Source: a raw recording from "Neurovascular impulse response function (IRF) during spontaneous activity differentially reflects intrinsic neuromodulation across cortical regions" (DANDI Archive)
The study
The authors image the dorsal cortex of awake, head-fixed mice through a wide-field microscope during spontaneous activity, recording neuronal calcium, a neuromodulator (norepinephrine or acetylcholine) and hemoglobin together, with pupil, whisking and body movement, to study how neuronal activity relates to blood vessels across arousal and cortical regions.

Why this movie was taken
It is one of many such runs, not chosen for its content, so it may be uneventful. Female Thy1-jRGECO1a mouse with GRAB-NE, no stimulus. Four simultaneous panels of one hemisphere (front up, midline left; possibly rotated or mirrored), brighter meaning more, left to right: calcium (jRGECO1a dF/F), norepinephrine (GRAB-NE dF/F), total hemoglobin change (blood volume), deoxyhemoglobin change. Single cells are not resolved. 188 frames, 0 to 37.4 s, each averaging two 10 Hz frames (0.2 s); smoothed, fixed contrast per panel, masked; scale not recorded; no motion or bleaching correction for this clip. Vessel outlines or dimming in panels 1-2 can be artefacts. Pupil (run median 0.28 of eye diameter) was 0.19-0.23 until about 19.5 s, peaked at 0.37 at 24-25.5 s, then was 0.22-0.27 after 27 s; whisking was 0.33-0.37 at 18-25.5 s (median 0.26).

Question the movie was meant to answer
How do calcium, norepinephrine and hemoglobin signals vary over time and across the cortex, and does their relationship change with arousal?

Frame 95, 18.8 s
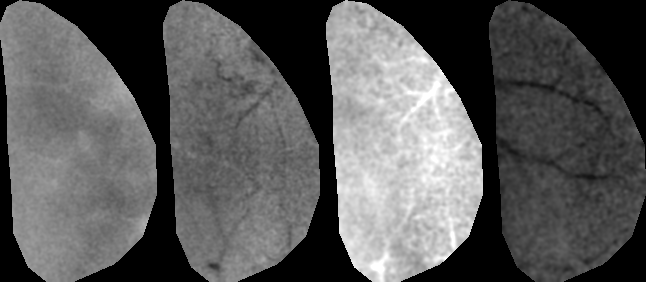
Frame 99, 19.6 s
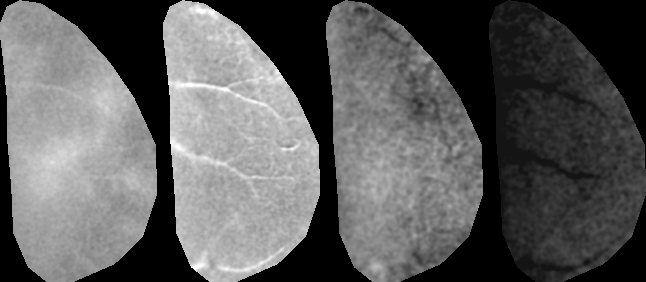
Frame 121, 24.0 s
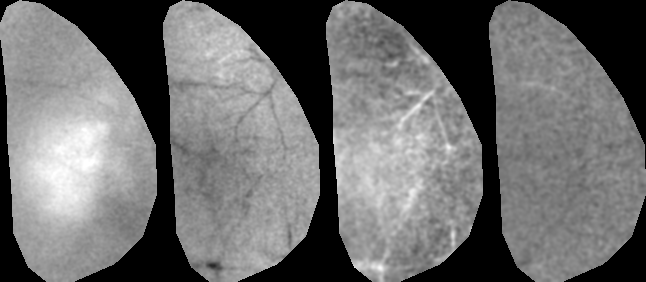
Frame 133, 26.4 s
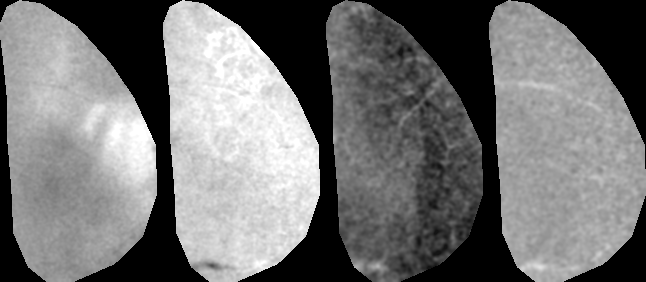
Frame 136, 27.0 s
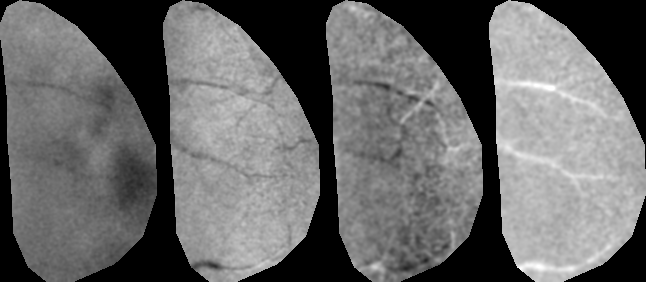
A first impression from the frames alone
Arousal separates oxygenation from blood volume: deoxyhemoglobin stays low although much of the cortex is blood-poor. In the quiet period, low blood volume tends to come with, or be followed by, raised deoxyhemoglobin (10.6, 13.8 s). From 19.6 to about 25.6 s that pairing breaks. Total hemoglobin is low over much of the cortex at 20.2-22.4 s and stays low frontally to 24.4 s, yet deoxyhemoglobin stays below its usual grey level throughout. After 26.4 s the usual pairing returns. The notes treat the single-frame drops as partly optical, but the whole six-second plateau is not explained. Inference: faster flow through narrower vessels (higher pressure, norepinephrine tone) or better arterial oxygenation from faster breathing could raise oxygenation without volume; breathing is known to affect cortical oxygen during movement. A movement-related change in reflectance or spectral unmixing could give the same plateau.

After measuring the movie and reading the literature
Low-deoxyhemoglobin plateau in arousal, probably mostly optical
During one arousal episode deoxygenated hemoglobin read about 2 µM lower for several seconds than blood volume predicts, but 7 of 8 vein segments did not share the drop and it follows a non-vascular light gradient, so much of it is probably a movement-related optical error.

The tests that would decide the cause cannot be run: raw reflectance at each wavelength, body movement, breathing and blood flow are not supplied.

More blood normally washes out deoxyhemoglobin. In the quiet part of this clip deoxyhemoglobin mirrors total hemoglobin about 0.4 s later (r = -0.86). In the arousal episode it does not rebound: for 20.6-25.6 s the pairing predicts +1.17 µM and -0.93 is seen, lower than all 49 held-out windows. The plateau is therefore in the data, once in this movie. The cortex is not blood-poor throughout: volume is low until about 22.4 s, then normal or raised, and near neutral frontally. The deepest falls begin before the pupil rise, after ordinary volume waves.

Draining veins are the internal test. If blood became better oxygenated, veins should fall more than tissue. Here 7 of 8 vein segments are off by more than one reference spread, though the mid-medial vein follows. Two brief dips show a medial dark band that ignores vessels, and paired vessel edges appear just after one. The plateau map resembles the dips. A separate middle strip follows the medial-lateral gradient (r 0.84 without dips, 0.06 outside the event); allowing for it leaves about -1 µM, within the held-out range. I infer that a movement-related red-reflectance error makes up much of the plateau.

Because total and deoxyhemoglobin are calculated from two reflectance colours relative to the run average, a change in one colour can produce this separation. Averaging two frames cannot make a six-second plateau, and clipping is slight (0.3%). The excerpt was chosen for varying pupil, so it favours such events.

In the other movies deoxyhemoglobin is below prediction in 8 of 8 events I picked, but beyond held-out windows in 5 of 8. In the three such events of 16124033 and 16124034 most veins share the fall, so some real oxygenation is likely, but volume rises too. In 16124026 veins follow at flat volume, yet similar values occur in 2 of 35 held-out windows. In 16124017 the fall at flat volume is clear but 4 of 6 vein segments are off. No event, 0 of 9, passes all three tests.

Nearest known work is Zhang et al. (PMC6893036): locomotion raises cortical oxygenation without volume increase, in veins too, linked to breathing. The source description reports norepinephrine-linked constriction and altered coupling in arousal; its paper could not be read. Nothing demonstrated here is new. The useful lesson is to check veins before reading single-clip deoxyhemoglobin plateaus as oxygen.

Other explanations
1. Wholly optical in this clip (about 25%). For: as above. Against: mid-medial vein follows; HbR falls below held-out windows with most veins following in 33 and 34, so some real fall in arousal is likely.

2. Mostly or wholly real oxygenation, from breathing, arterial saturation or faster flow (about 15%). For: the same sign in 8 of 8 other events (5 of 8 beyond held-out windows); 16124026 veins follow at flat HbT; known biology (PMC6893036). Against: 7 of 8 vein segments here, non-vascular band, and 16124026 not beyond held-out windows (2 of 35). A norepinephrine-constriction version has NE panel +1.17% in the plateau vs -0.50 before, but NE is probably corrected with the same hemoglobin estimate, and HbT rises in events of 33, 34 and 06.

3. Lag from the HbT wave at 18.8 s (about 5%). Explains the start only; lag is about 0.4 s and HbR stays low over 5 s longer.

4. Lower oxygen use. Unlikely: calcium is higher.

5. Bleaching or drift. Unlikely: HbR is positive before and after.

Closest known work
PMC6893036 (opened; Zhang et al. 2019), nearest. Same: oxygenation rises cortex-wide with behaviour, including frontal cortex where volume does not rise; persists when vasodilation is blocked; seen in parenchyma, arterial and venous blood; tied to respiration. Differs: locomotion rather than pupil-linked arousal, no NE sensor or wide-field calcium, and veins share the rise, whereas here 7 of 8 segments do not. Left as new: nothing demonstrated; only the untested norepinephrine link.

PMC8802326 (opened). Review: respiration tied to movement and arousal raises oxygenation independent of local dilation.

PMC10592480 (opened). Wide-field Thy1-jRGECO1a; locomotion raises HbT and HbO and lowers HbR, as in the 33 and 34 events here; no separation.

PMC11209646 (opened). Arousal-related separation of voltage and volume-weighted hemodynamics, also frontal; notes fast global transients as noise. HbR not separated.

PMC11177117 (opened). Instrument paper.

PMC4922613 (abstract only). Global hemodynamic component in awake cortex.

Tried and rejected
- My first version called the finding "already known" and about half real; the held-out and per-vein tests weakened that: 16124026, its cleanest replicate, is not beyond held-out windows, and 7 of 8 vein segments in the main movie are off.
- First vein mask dropped the middle vein; repeated with all veins and by segment. The mid-medial vein follows in a check.
- Pupil alone: shift p 0.12 for the main movie (r -0.46), 0.06 in 33, below 0.01 in 17 and 34, 0.58 in 06.
- Gradient against whole-hemisphere HbR (r 0.94) is partly algebraic; repeated with a separate middle strip.
- Gradient as a pure artefact meter: rejected.
- NE rise as independent support: rejected.
- Display clipping: 0.3% of pixels in the main event, at most 3.7% in others, too little to make the plateau.

